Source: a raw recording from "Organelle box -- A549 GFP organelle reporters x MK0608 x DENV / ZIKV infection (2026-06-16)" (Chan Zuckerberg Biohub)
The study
Live human A549 lung adenocarcinoma cells carrying a GFP organelle marker and an mCherry virus reporter are imaged with or without dengue or Zika virus, and with the replication inhibitor MK-0608 or its solvent DMSO. With this marker, the wells are uninfected or Zika-infected, each with DMSO or 30 uM MK-0608.

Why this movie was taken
It is one of 9 fields of well A6, the uninfected DMSO control; fields may overlap and are not independent replicates. Top left, GFP-G3BP1, a stress granule marker (maximum projection, which may miss part of the cells' depth). Top right, label-free phase, one plane. Bottom left, mCherry pAL17, a ZIKV translocation sensor; from general knowledge, such sensors sit in the endoplasmic reticulum and enter the nucleus once cut by viral protease. Bottom right, merge: GFP green, mCherry magenta. Spinning-disk confocal, 0.353 µm per pixel; 4 frames at 0, 6, 12 and 18 h after the first, so events between frames are unseen. Fixed contrast, gamma 0.7; bright parts can saturate. No bleaching, drift or focus correction.

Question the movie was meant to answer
Without virus or antiviral, how are G3BP1 and the sensor distributed, and do they or the cells change over 18 h?

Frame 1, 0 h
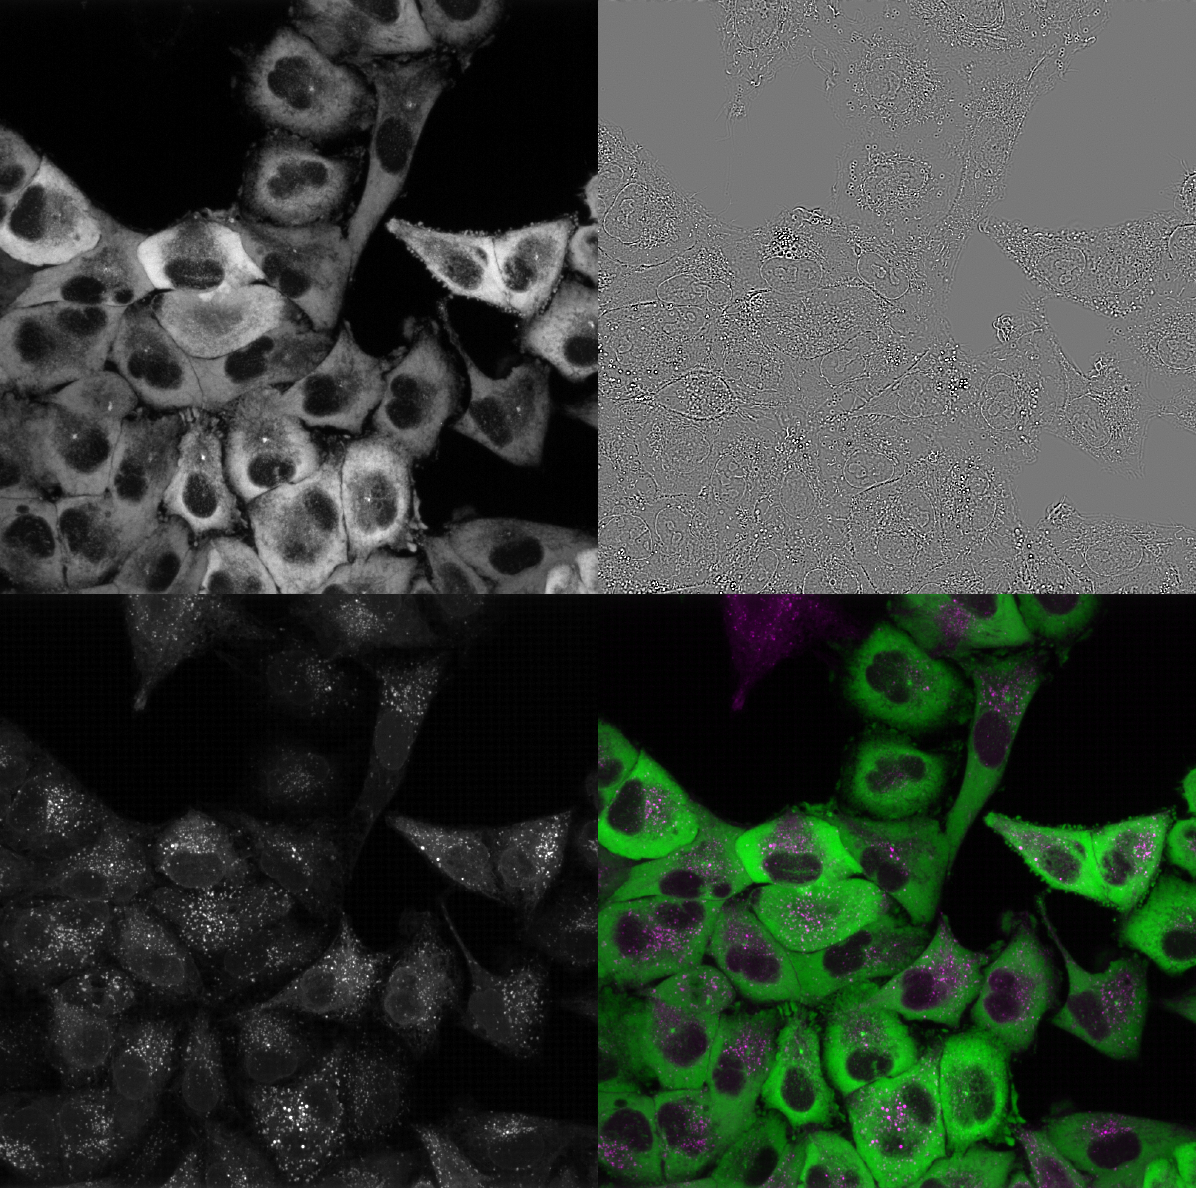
These uninfected A549 cells are in an unstressed, translating-type state: GFP-G3BP1 is spread through the cytoplasm and largely excluded from the nuclei. G3BP1 condenses untranslating mRNAs into stress granules in other work [PMC10830107], and Zika virus can block arsenite-induced granules [PMC6613768]. Here many cells carry no more than one or a few small bright spots, often near the nucleus, too sparse for a typical stress response and of unknown identity. G3BP1 level varies widely between neighbours, and one cell at the island's upper edge has sensor but almost no GFP, so reporter expression is uneven.

The pAL17 sensor should stay tethered at the endoplasmic reticulum unless viral protease frees its mCherry to enter the nucleus. It fits that uncut state: a faint reticular signal fills the cytoplasm and rims many nuclei without filling them. The brightest signal is in puncta clustered beside the nucleus, yet they add only about a quarter of the total. They are probably lysosomes, where mCherry can outlast its degraded fusion partner. One apparently binucleate cell carries unusually large puncta.

The cells form epithelial islands with open space to spread into, covering a little over three quarters of the field, and several nuclei look lobed or paired. They are probably also cycling: one rounded, lens-shaped cell has lost its G3BP1-free nucleus, shows a faint plate-like shadow and keeps sensor puncta out of a central zone, as a cell in mitosis would. The next 18 h test whether this baseline holds through growth and solvent exposure.

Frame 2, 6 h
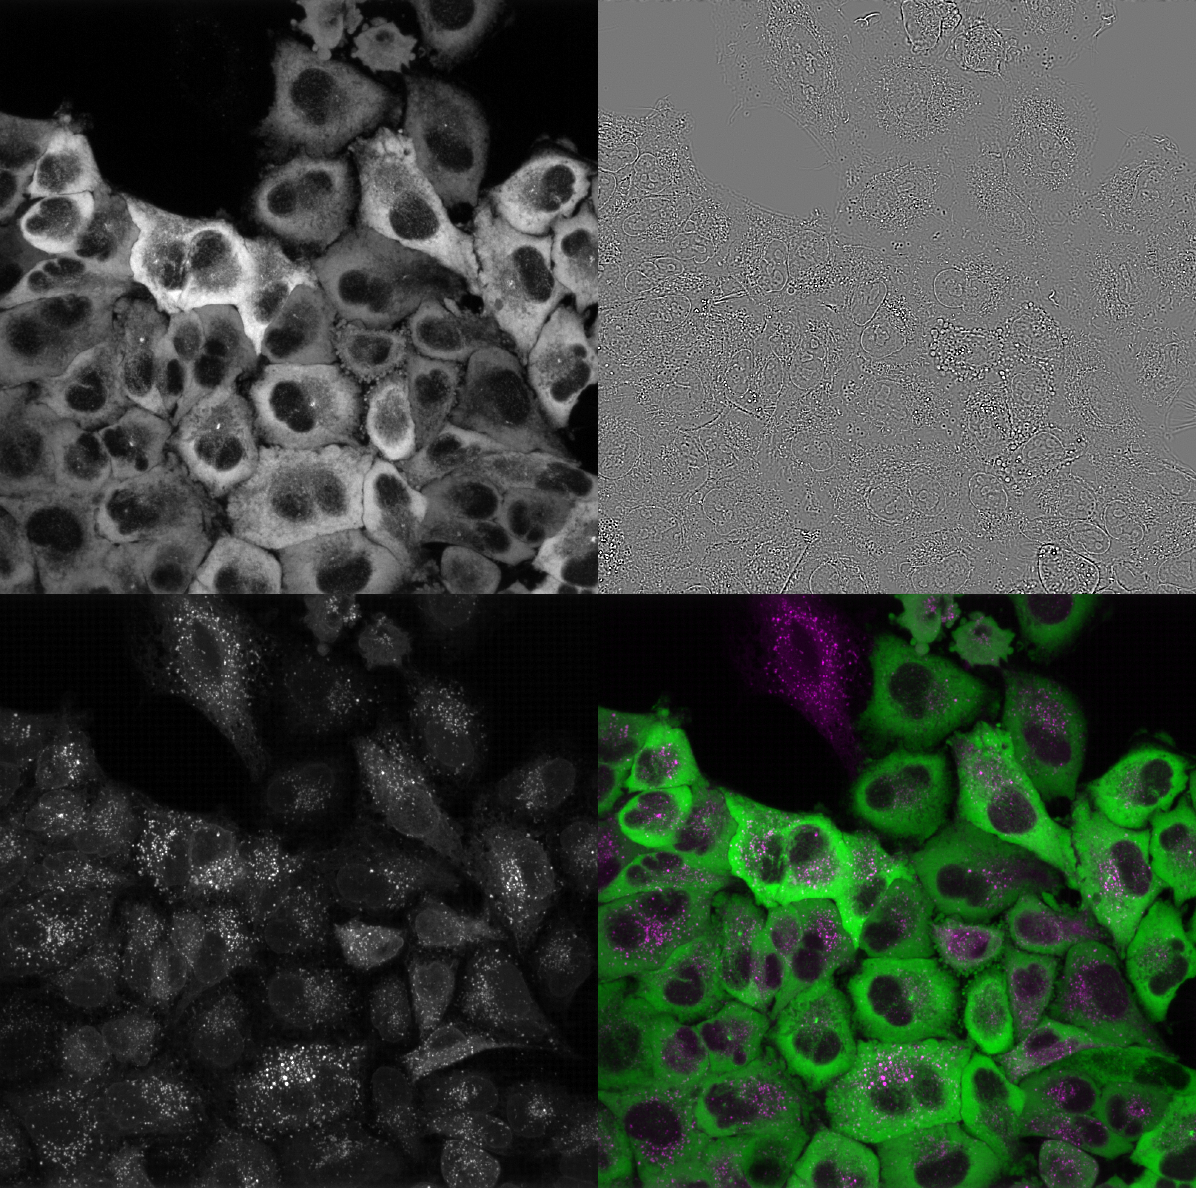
The epithelial island is closing its open space: A549 cells now fill most of the gap that lay inside it, and cell cover rises from about 78% to 89% of the field, through migration, spreading and probably proliferation. Cells are more tightly packed, and some small neighbours sit together like recent daughters. A rounded cell at the lower edge with no clear nuclear outline may be dividing, but a 6 h gap with possible drift makes most cells hard to match.

G3BP1 stays spread through the cytoplasm and excluded from most nuclei, with only isolated bright spots, so neither crowding nor DMSO has brought a visible stress-granule response by this time. Two small, rounded, blebbing cells at the upper margin keep only a small G3BP1-poor nuclear area; they may be dying, poorly attached or newly divided, and do not represent the population.

pAL17 keeps its earlier pattern, with bright perinuclear puncta over a fainter reticulum that rims the nuclei. The binucleate cell with unusually large puncta appears to be the one seen at 0 h, fitting lasting lysosomal build-up. A few compact cells show more diffuse sensor, including over the nucleus in one. None has the uniformly bright nuclei that appear later in Zika-infected wells of this experiment, so cell thickness is the likelier cause than cleavage. The cell almost lacking GFP still has a dim nucleus.

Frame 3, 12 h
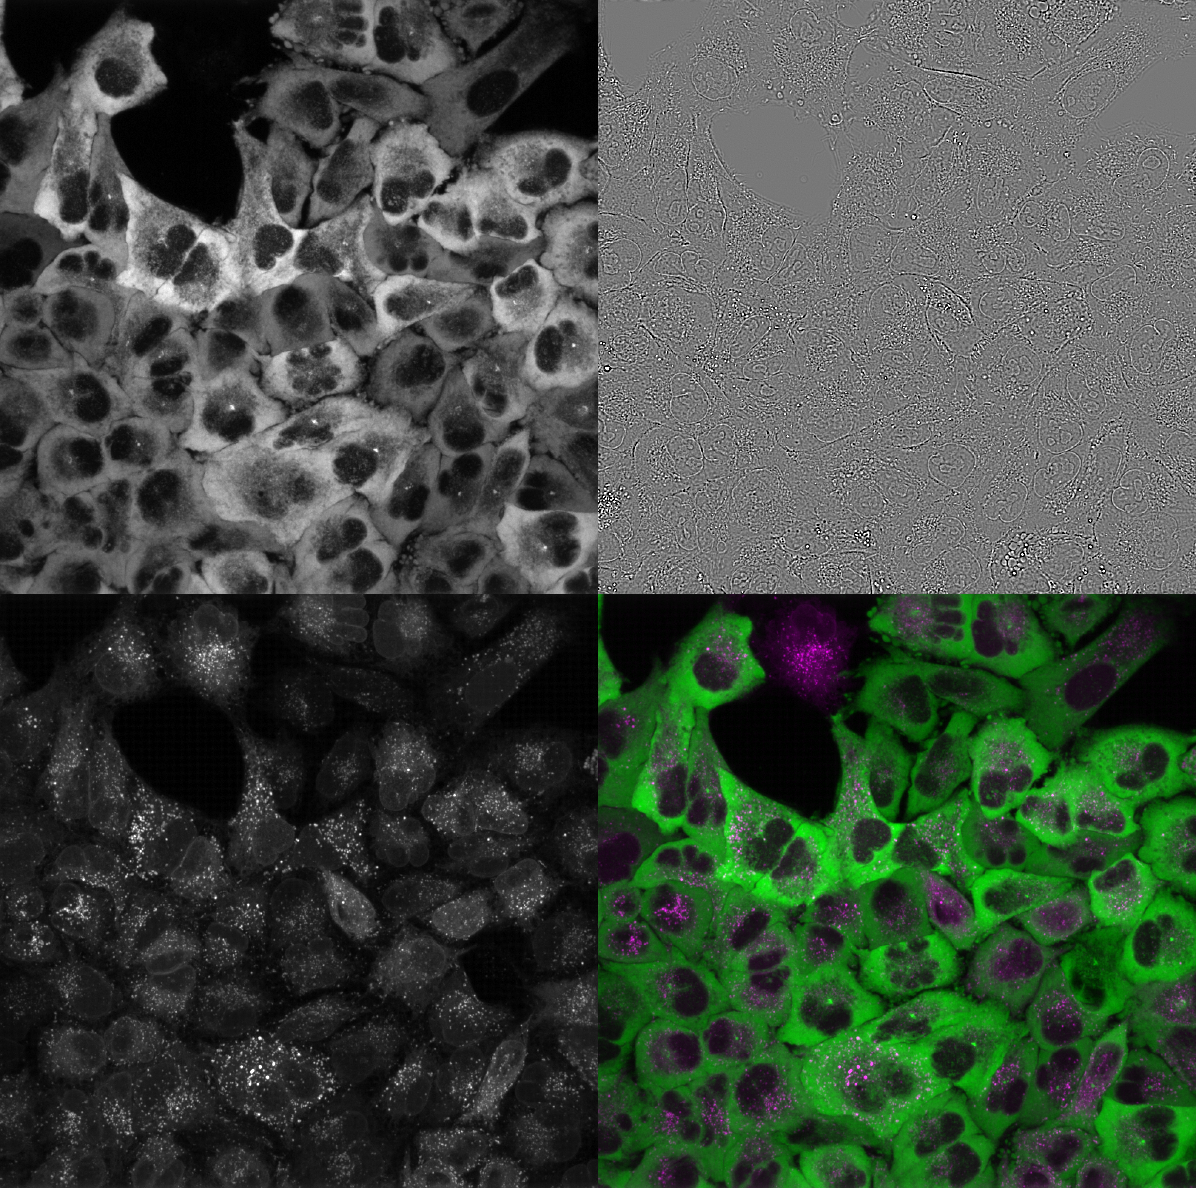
The A549 cells keep closing their free edge: sheet cells stretch along both sides of the remaining bay, about 1,200 µm², and the cell almost lacking GFP now sits across its mouth, so the open space is nearly ringed. Cover reaches about 95%, a smaller gain than in the first 6 h as free space runs out. The GFP-poor cell has also changed from elongated to compact. Its pAL17 puncta have drawn into a cluster beside the nucleus, their spread falling from about 14 to 8 µm, and its nucleus now looks lobed. This fits lysosomes gathering near the centrosome as a migrating cell rounds up, though that is a guess. The two blebbing cells are no longer recognisable, whether by detachment, spreading, movement or drift.

GFP-G3BP1 remains diffuse and cytoplasmic despite denser packing. Several cells carry a single bright spot next to the nucleus, unlike the many scattered granules of a typical stress response. Several nuclei are strongly lobed or multiple, and a few are comb-like. Past mitotic errors could do this, but so could microtubule pulling or cell shape, and the lobing the GFP-poor cell gained in 6 h without an obvious division favours a shape change, if it is the same cell.

The large-puncta cell persists, consistent with slow lysosomal turnover. A compact cell with diffuse sensor has a nucleus darker than its cytoplasm, arguing against cleavage there; others are less clear.

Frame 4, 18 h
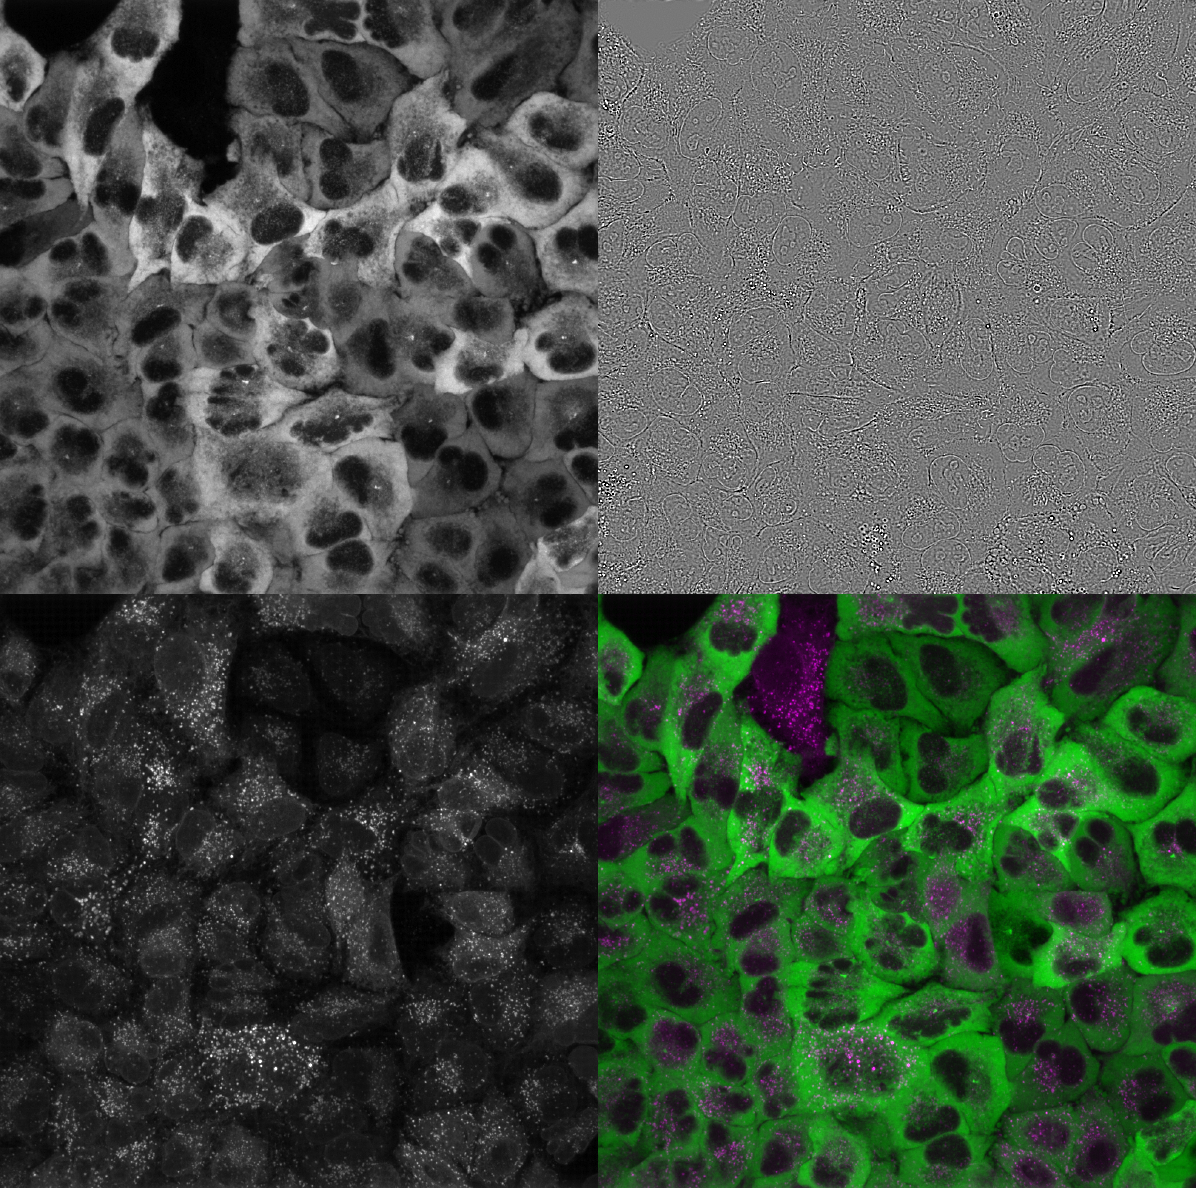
The A549 sheet has nearly closed: the bay ringed at 12 h is now filled, chiefly by the cell almost lacking GFP, which has spread into an elongated shape through it. That gap looks empty in GFP only because this cell carries so little; phase and the sensor show it is occupied, and clear open space remains mainly at one upper corner. Cover is about 99%. By rough count the field now holds about 80 cells against 40-odd at 0 h, far more than the added area alone would explain, so proliferation and some entry at the borders, as well as spreading, have filled it. In the GFP-poor cell, pAL17 puncta have scattered along the cell body, back to a spread near 13 µm, and the nucleus is again a smooth oval. If it is the same cell, both changes were reversible and probably followed cell shape.

GFP-G3BP1 remains diffuse and cytoplasmic, with single juxtanuclear spots in some cells. Most such spots do not coincide with a pAL17 punctum, and one lies in a cell almost lacking sensor, so the sensor puncta do not explain them. No stress-granule response is visible at any of the four time points.

The sensor keeps its bright puncta over a diffuse, nucleus-rimming signal, including in the large-puncta cell, without widespread nuclear accumulation; a few diffuse cells lack a clear nuclear outline but are not the evenly filled nuclei of infected wells. Strongly lobed nuclei sit in otherwise intact cells. Overall, closing and packing of the sheet is the main change in this control field.

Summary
A549 cells form an epithelial sheet that spreads into free space. At 0 h, islands border wide gaps and cover about 78% of the field. By 6 h the inner gap is mostly filled (89%), by 12 h the remaining bay is nearly ringed (95%), and by 18 h a cell with almost no GFP has spread through it (99%). Rough counts rise from 40-odd to about 80 cells, so proliferation probably adds to migration and spreading. One cell at 0 h looks mitotic, but no division was followed and drift or entry at the borders may have changed which cells are in view.

G3BP1, an RNA-binding protein, stays diffuse in the cytoplasm and largely excluded from nuclei at all four times. In other work it condenses untranslating mRNAs into stress granules [PMC10830107]; no comparable response appears here, so crowding and DMSO did not visibly trigger one.

The pAL17 sensor forms a faint cytoplasmic reticulum that rims nuclei, as an uncut, membrane-tethered protein would, plus bright puncta often beside the nucleus. The puncta hold only about a quarter of its signal, and this share does not change. They are probably lysosomes, where mCherry fluorescence persists [PMC3931630]. The same large-puncta cell appears to persist from 0 to 18 h, consistent with slow clearance.

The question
The movie answers this for one field. All four frames show diffuse, cytoplasmic G3BP1 and tethered-looking sensor with puncta, without scattered stress granules or widespread nuclear sensor. Both would be visible: in a Zika-infected well of the same experiment, by 12 h many nuclei fill evenly with sensor and many cells show numerous G3BP1 granules. The clearest change is in the cells: the sheet fills its gaps fastest in the first 6 h and ever more slowly as space runs out, while cells pack tightly. Sensor brightness per covered area also rises by roughly 40% and G3BP1 by about 15%; rises also occur in a second field of this well and in an uninfected MK-0608 field, so thicker, packed cells or reporter build-up could explain them.

Several limits remain. Brief granules could fall between frames, and the projection may miss some. A few compact cells with diffuse sensor, most obvious from 6 h, have no clear nuclear outline, though none matches the evenly filled nuclei of infected cells. Puncta identity is unknown, and both reporters vary between cells. One field cannot separate DMSO effects from normal growth or represent independent wells.

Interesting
1. Nuclei become strikingly lobed in some intact cells. Many are bilobed at 0 h; from 12 h a few have comb-like nuclei with G3BP1-containing cytoplasm apparently filling the clefts. Failed mitosis, crowding, light damage, microtubule pulling near the centrosome (proposed for lobed HL-60 nuclei, PMC516025) or a property of this line could explain this. Lobed nuclei also occur in the other control fields viewed, and the GFP-poor cell's nucleus looks oval, then lobed, then oval, which favours a reversible shape change if it is one cell. The shapes are clear, but an increase over time is uncertain. DNA, lamin and centrosome labels, frequent imaging and unilluminated or DMSO-free controls would test it.

2. Single G3BP1 spots sit beside nuclei in some cells from 0 h, mostly without a sensor punctum, including one in a cell with almost no sensor at 18 h. They occur in other uninfected fields too. They could be centrosome-associated condensates or reporter aggregates. Their presence is clear, their identity is not. Staining for pericentrin, poly(A) RNA and endogenous G3BP1, plus cycloheximide, would help.

3. In the GFP-poor cell, pAL17 puncta cluster when it is compact at 12 h (spread about 8 µm, against 14 at 6 h) and scatter again when it elongates at 18 h (13 µm), suggesting organelle transport linked to shape. This is one tentatively tracked cell, so confidence is moderate. LAMP1 labelling, microtubule disruption and micropatterned cells would test it.

